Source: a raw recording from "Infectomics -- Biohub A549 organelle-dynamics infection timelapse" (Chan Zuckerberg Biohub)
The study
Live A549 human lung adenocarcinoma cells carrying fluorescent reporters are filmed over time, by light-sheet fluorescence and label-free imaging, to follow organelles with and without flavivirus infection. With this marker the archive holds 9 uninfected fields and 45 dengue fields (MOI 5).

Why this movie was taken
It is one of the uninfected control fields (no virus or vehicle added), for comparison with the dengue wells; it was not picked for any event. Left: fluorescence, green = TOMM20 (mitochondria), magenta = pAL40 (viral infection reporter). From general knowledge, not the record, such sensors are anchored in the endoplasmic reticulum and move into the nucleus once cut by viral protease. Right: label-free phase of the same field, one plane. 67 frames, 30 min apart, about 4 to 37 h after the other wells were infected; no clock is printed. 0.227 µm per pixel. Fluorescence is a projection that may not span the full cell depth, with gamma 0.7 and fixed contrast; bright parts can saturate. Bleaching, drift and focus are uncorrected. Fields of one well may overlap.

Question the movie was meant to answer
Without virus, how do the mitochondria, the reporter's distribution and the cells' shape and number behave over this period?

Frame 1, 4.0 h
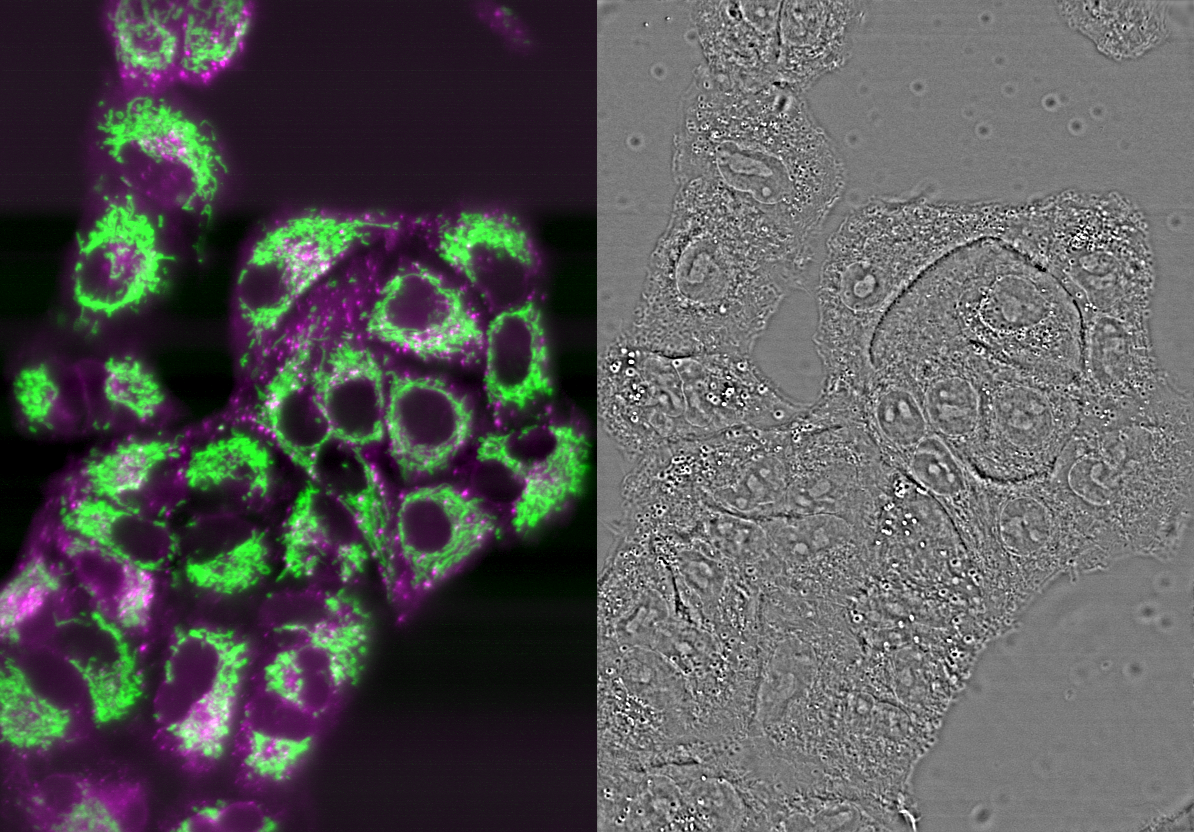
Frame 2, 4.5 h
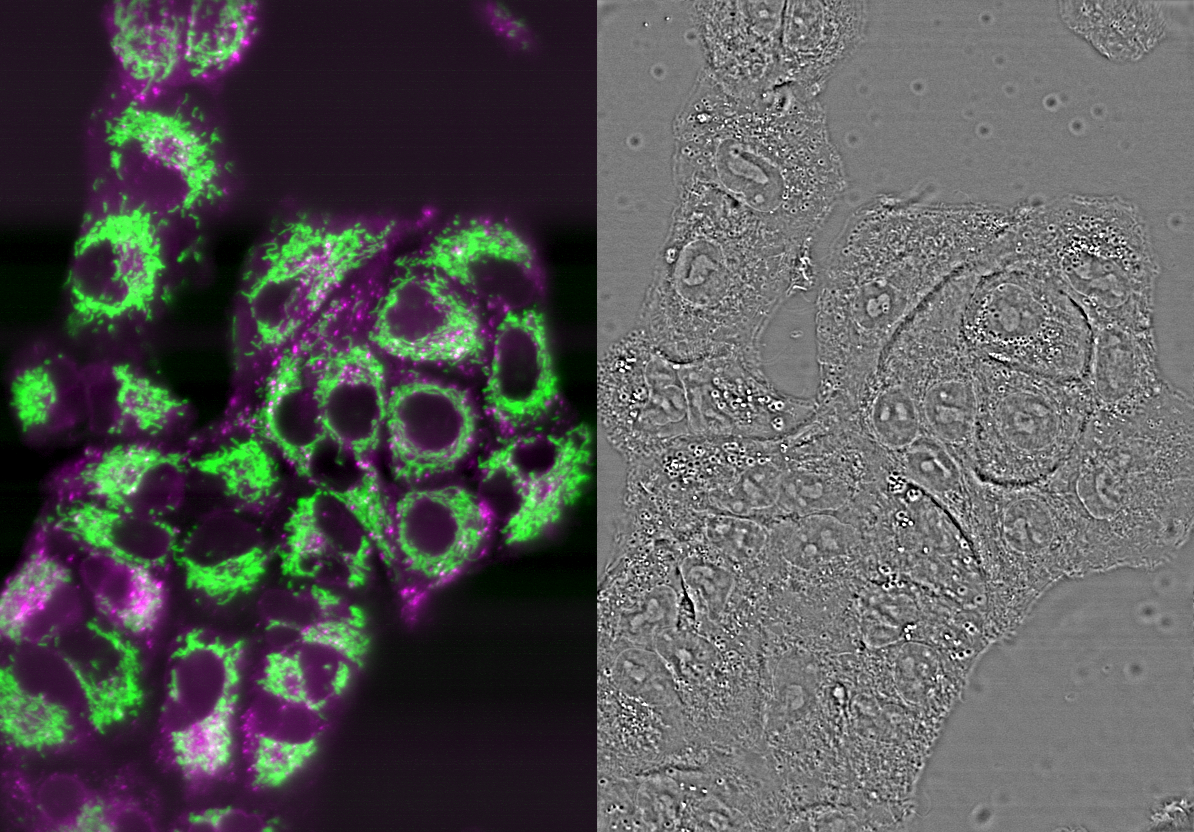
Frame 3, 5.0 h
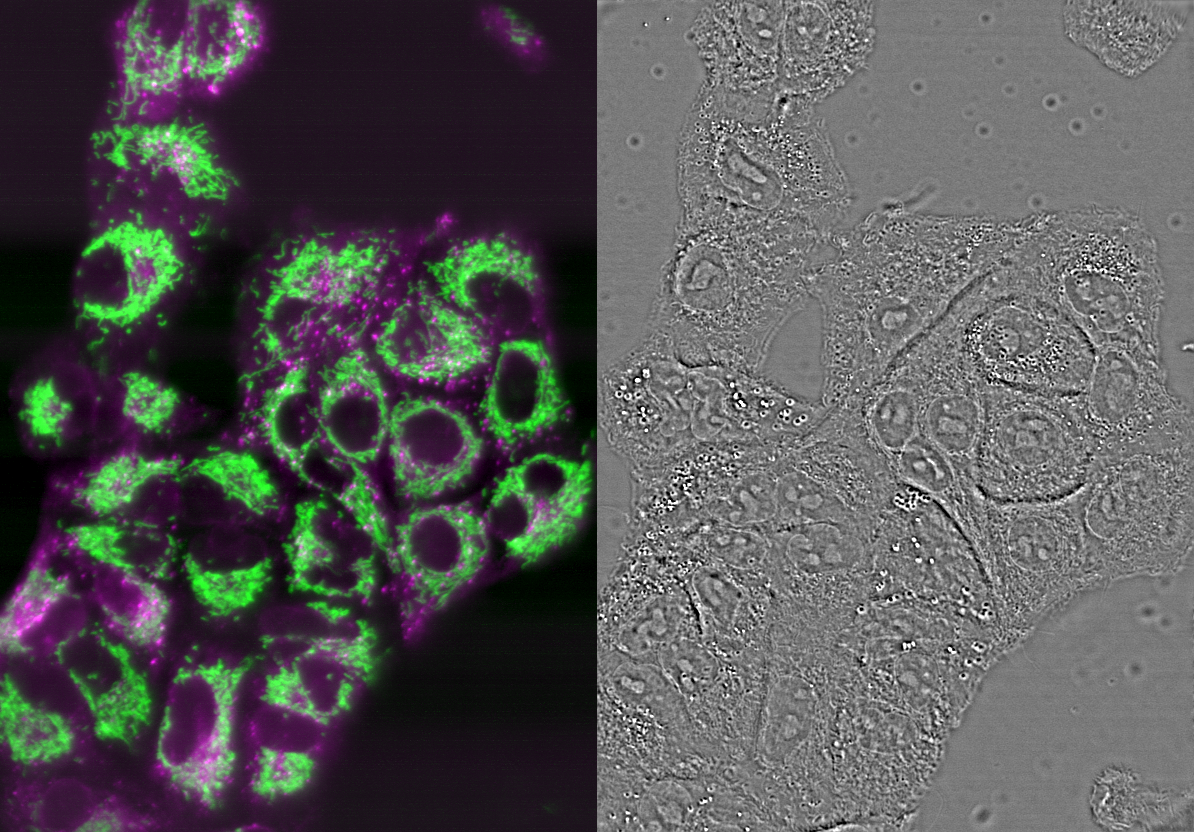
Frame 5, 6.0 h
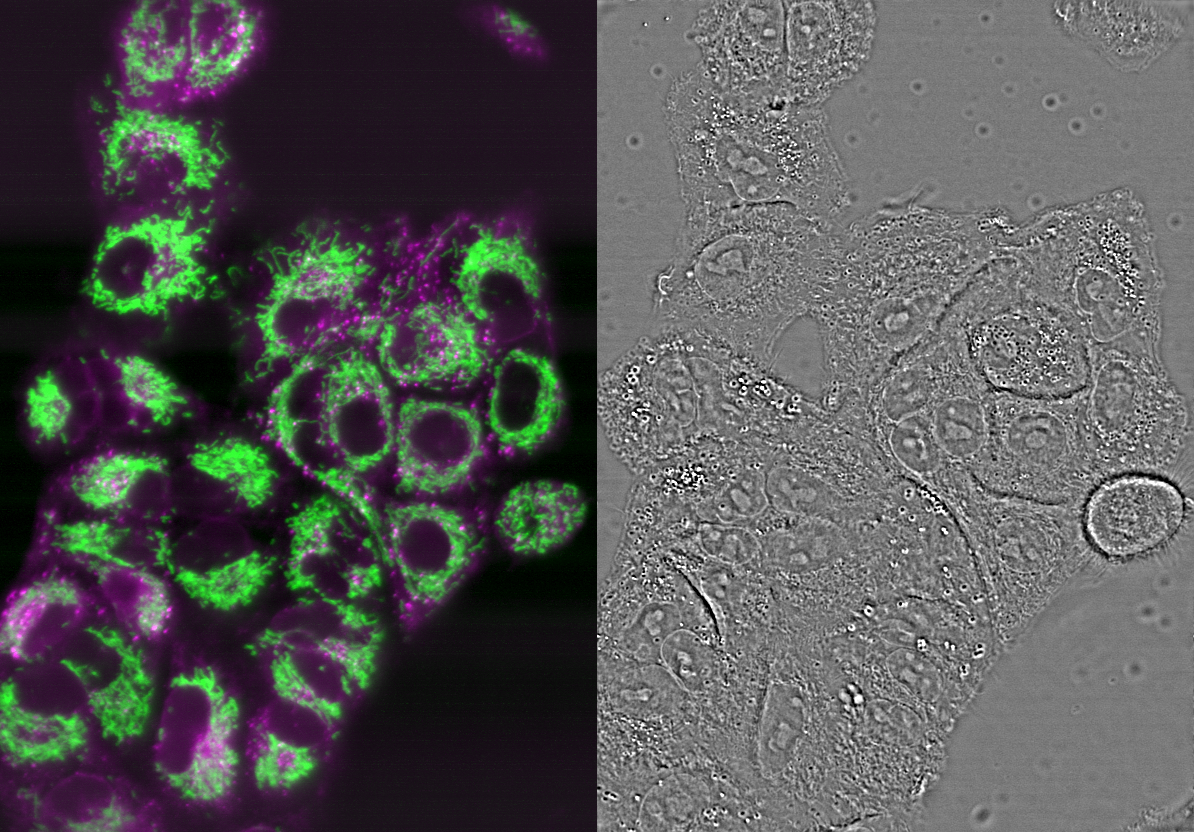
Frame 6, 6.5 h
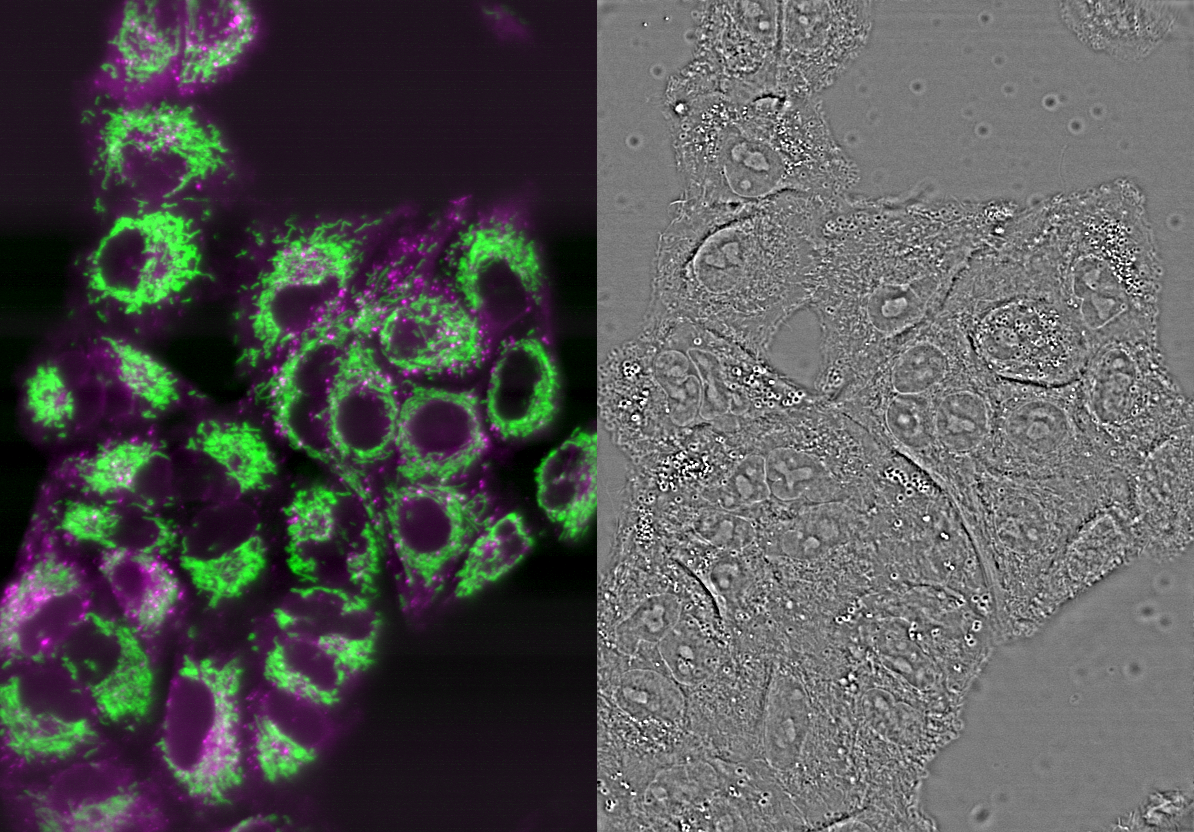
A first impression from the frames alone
Mitochondrial caps may close into perinuclear rings hours before division. Seen: both central-lower cells hold one-sided TOMM20 caps for about the first 9 h. They extend around the nucleus from about 14 h and are near-complete rings by 18-19 h; the lower cell rounds at 20.0 h and the upper divides by 20.5-21 h. The left-column and lower-left cells also go from cap or crescent to ring before dividing, and the upper-margin cell is ringed before its division. The daughters of the central-lower cells go back to caps and arcs. The notes treat each change as reversible jostling. Inference: layout may follow cell-cycle stage, with caps in G1 and rings in S/G2 as cells and nuclei enlarge and microtubules reorganise. Against it, some ringed cells never divide here (the binucleate cell, a right-edge cell), and cells ringed from the start show no transition.

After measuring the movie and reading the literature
Some mitochondrial caps become rings before division
In 5 of 23 dividing cells that could be measured, mitochondria heaped on one side of the nucleus spread clearly further around it in the hours before division, but most were already ringed, five entered division incompletely ringed, and two of 23 cells not seen to divide made the same change, so a cell-cycle rule is not shown.

The key test, alignment of many cells to mitosis against non-dividing cells, came out against a general rule. The other needed tests, a phase reporter and matching for cell area and thickness, could not be run.

In the central-lower island, two cells face each other with nuclei pressed together and mitochondria heaped to one side. In the lower cell TOMM20 covers 0.30-0.46 of the nuclear edge until 6 h before rounding, then 0.99 at 2 h before. The upper cell climbs from about 0.3 to 0.9, starting earlier. That part of the reader's account is right.

It does not extend to dividing cells in general. Of 23 dividers measurable in three uninfected movies, 5 rose by more than 0.2, 14 were already at or above 0.8 about 7 h before division, and the mean change was 0.06 against 0.03 in 23 controls. Five of 25 dividers were still below 0.8 in the last 1.5 h, some plainly crescents. The field the reader watched carries most of the rise (+0.122, against -0.012 and +0.048 in the other two).

Some results lean the other way. No control rose by more than 0.2 in the same late window (p = 0.049), though that vanishes at a cut of 0.15, or when the earlier window is included, where two control cells did. Cells starting below 0.7 gained more if they divided (0.26 against 0.08, p = 0.11). End coverage was higher in dividers in one of six settings (p = 0.016). A modest effect limited to capped cells is not excluded.

The G1 half also fails as a rule: daughters of the cell dividing at frame 23 are ringed from about an hour after birth, whereas daughters of the lower facing cell become capped.

My preferred reading is nuclear position in crowded cells, at about 40%. The facing nuclei are 11-13 µm apart while capped and part to 25 µm as the lower ring closes, the two moving together within about half an hour. But this is one pair, the upper cell began to close before the nuclei parted, and nuclei also enlarge. That they are sisters is inferred. Cause and mechanism are untested.

The projection may not span the cell depth, so mitochondria over or under the nucleus could contribute. Bleaching and saturation are unlikely to explain the main cases, because thresholds are local. All fields are from one well, and outlines and exclusions were not blind.

Nearest opened paper: PMC8301041, radial Tom20 gradients by cycle stage. What is left as new is a small description in 5 of 23 cells; my limited searches found no match.

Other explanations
1. Cell-cycle rule, G1 cap to S/G2 ring: about 12% as a general rule. For: 5 of 23 rises, the facing pair, greater nuclear growth in dividers, 20 of 25 ringed at the end against 14 of 23 controls. Against: no mean rise over controls; five dividers end below 0.8; two daughters of the cell dividing at frame 23 are at 0.86-1.0 in frames 25-37 and one stays at 0.84-0.97 to the end. Decisive test, FUCCI or PCNA, not possible here.

2. A cycle-linked closure only in cells that start capped: about 20%. The starting-below-0.7 comparison points this way but does not reach significance (p = 0.11).

3. Late G2/prophase nuclear centring: about 15%, can coexist. Against: much of the rise is at -6 to -2 h.

4. Growth or flattening. Change versus nuclear area ratio in dividers: rho 0.22, p = 0.32. Cell area and thickness not measured; not excluded.

5. Limited projection depth: not excluded (about 10%). Mitochondria above or below the nucleus could enter or leave the imaged slab as cells change height.

6. Bleaching, saturation or threshold: unlikely to make the two main cases; no averaging over time is involved.

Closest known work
PMC8301041 (opened, passages), nearest: in fixed Vero cells staged by Aurora B or PCNA, Tom20 perinuclear-to-peripheral abundance gradients form right after division and increase in S/G2. Same: Tom20 and cycle stage. Differs: radial abundance, no angular coverage, no live tracking.
PMC2850381 (opened, passages): BICD2 recruits dynein to the nuclear envelope in G2 and governs nucleus-centrosome position. Same: G2 nuclear positioning. Differs: no mitochondrial coverage found in the passages read.
Abstract only: PMC4441460 (G1-S hyperfusion, mitotic fragmentation), PMC11076292 (actin waves and mitochondria), PMC11094012 (review of organelle positioning).
Left as new: only a description of angular closure in 5 of 23 A549 dividers, with no established link to the cycle.

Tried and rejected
Early contour tracks locked onto background or neighbours and were reseeded. Six control tracks (N6, N14, N15, N17, K2, K10) were excluded by eye, not blind; M12, O4, P2 and early M6 outlines remain imperfect. Dividers whose nucleus could not be traced were left out, including those at frames 39-40 (115,490), 60 and 61 in main; this may bias the counts. Controls may divide after filming, which would hide a real effect. Daughter-pair montages could not be shown, so opposed geometry was measured in one newborn pair only; its tracks merge from about frame 56, and the first version's claim of lasting mirror layout is withdrawn. What remains for later frames is that caps or arcs are seen by eye to frame 67. No dengue field was opened. The windows and the 0.2 cut were chosen after seeing example traces.

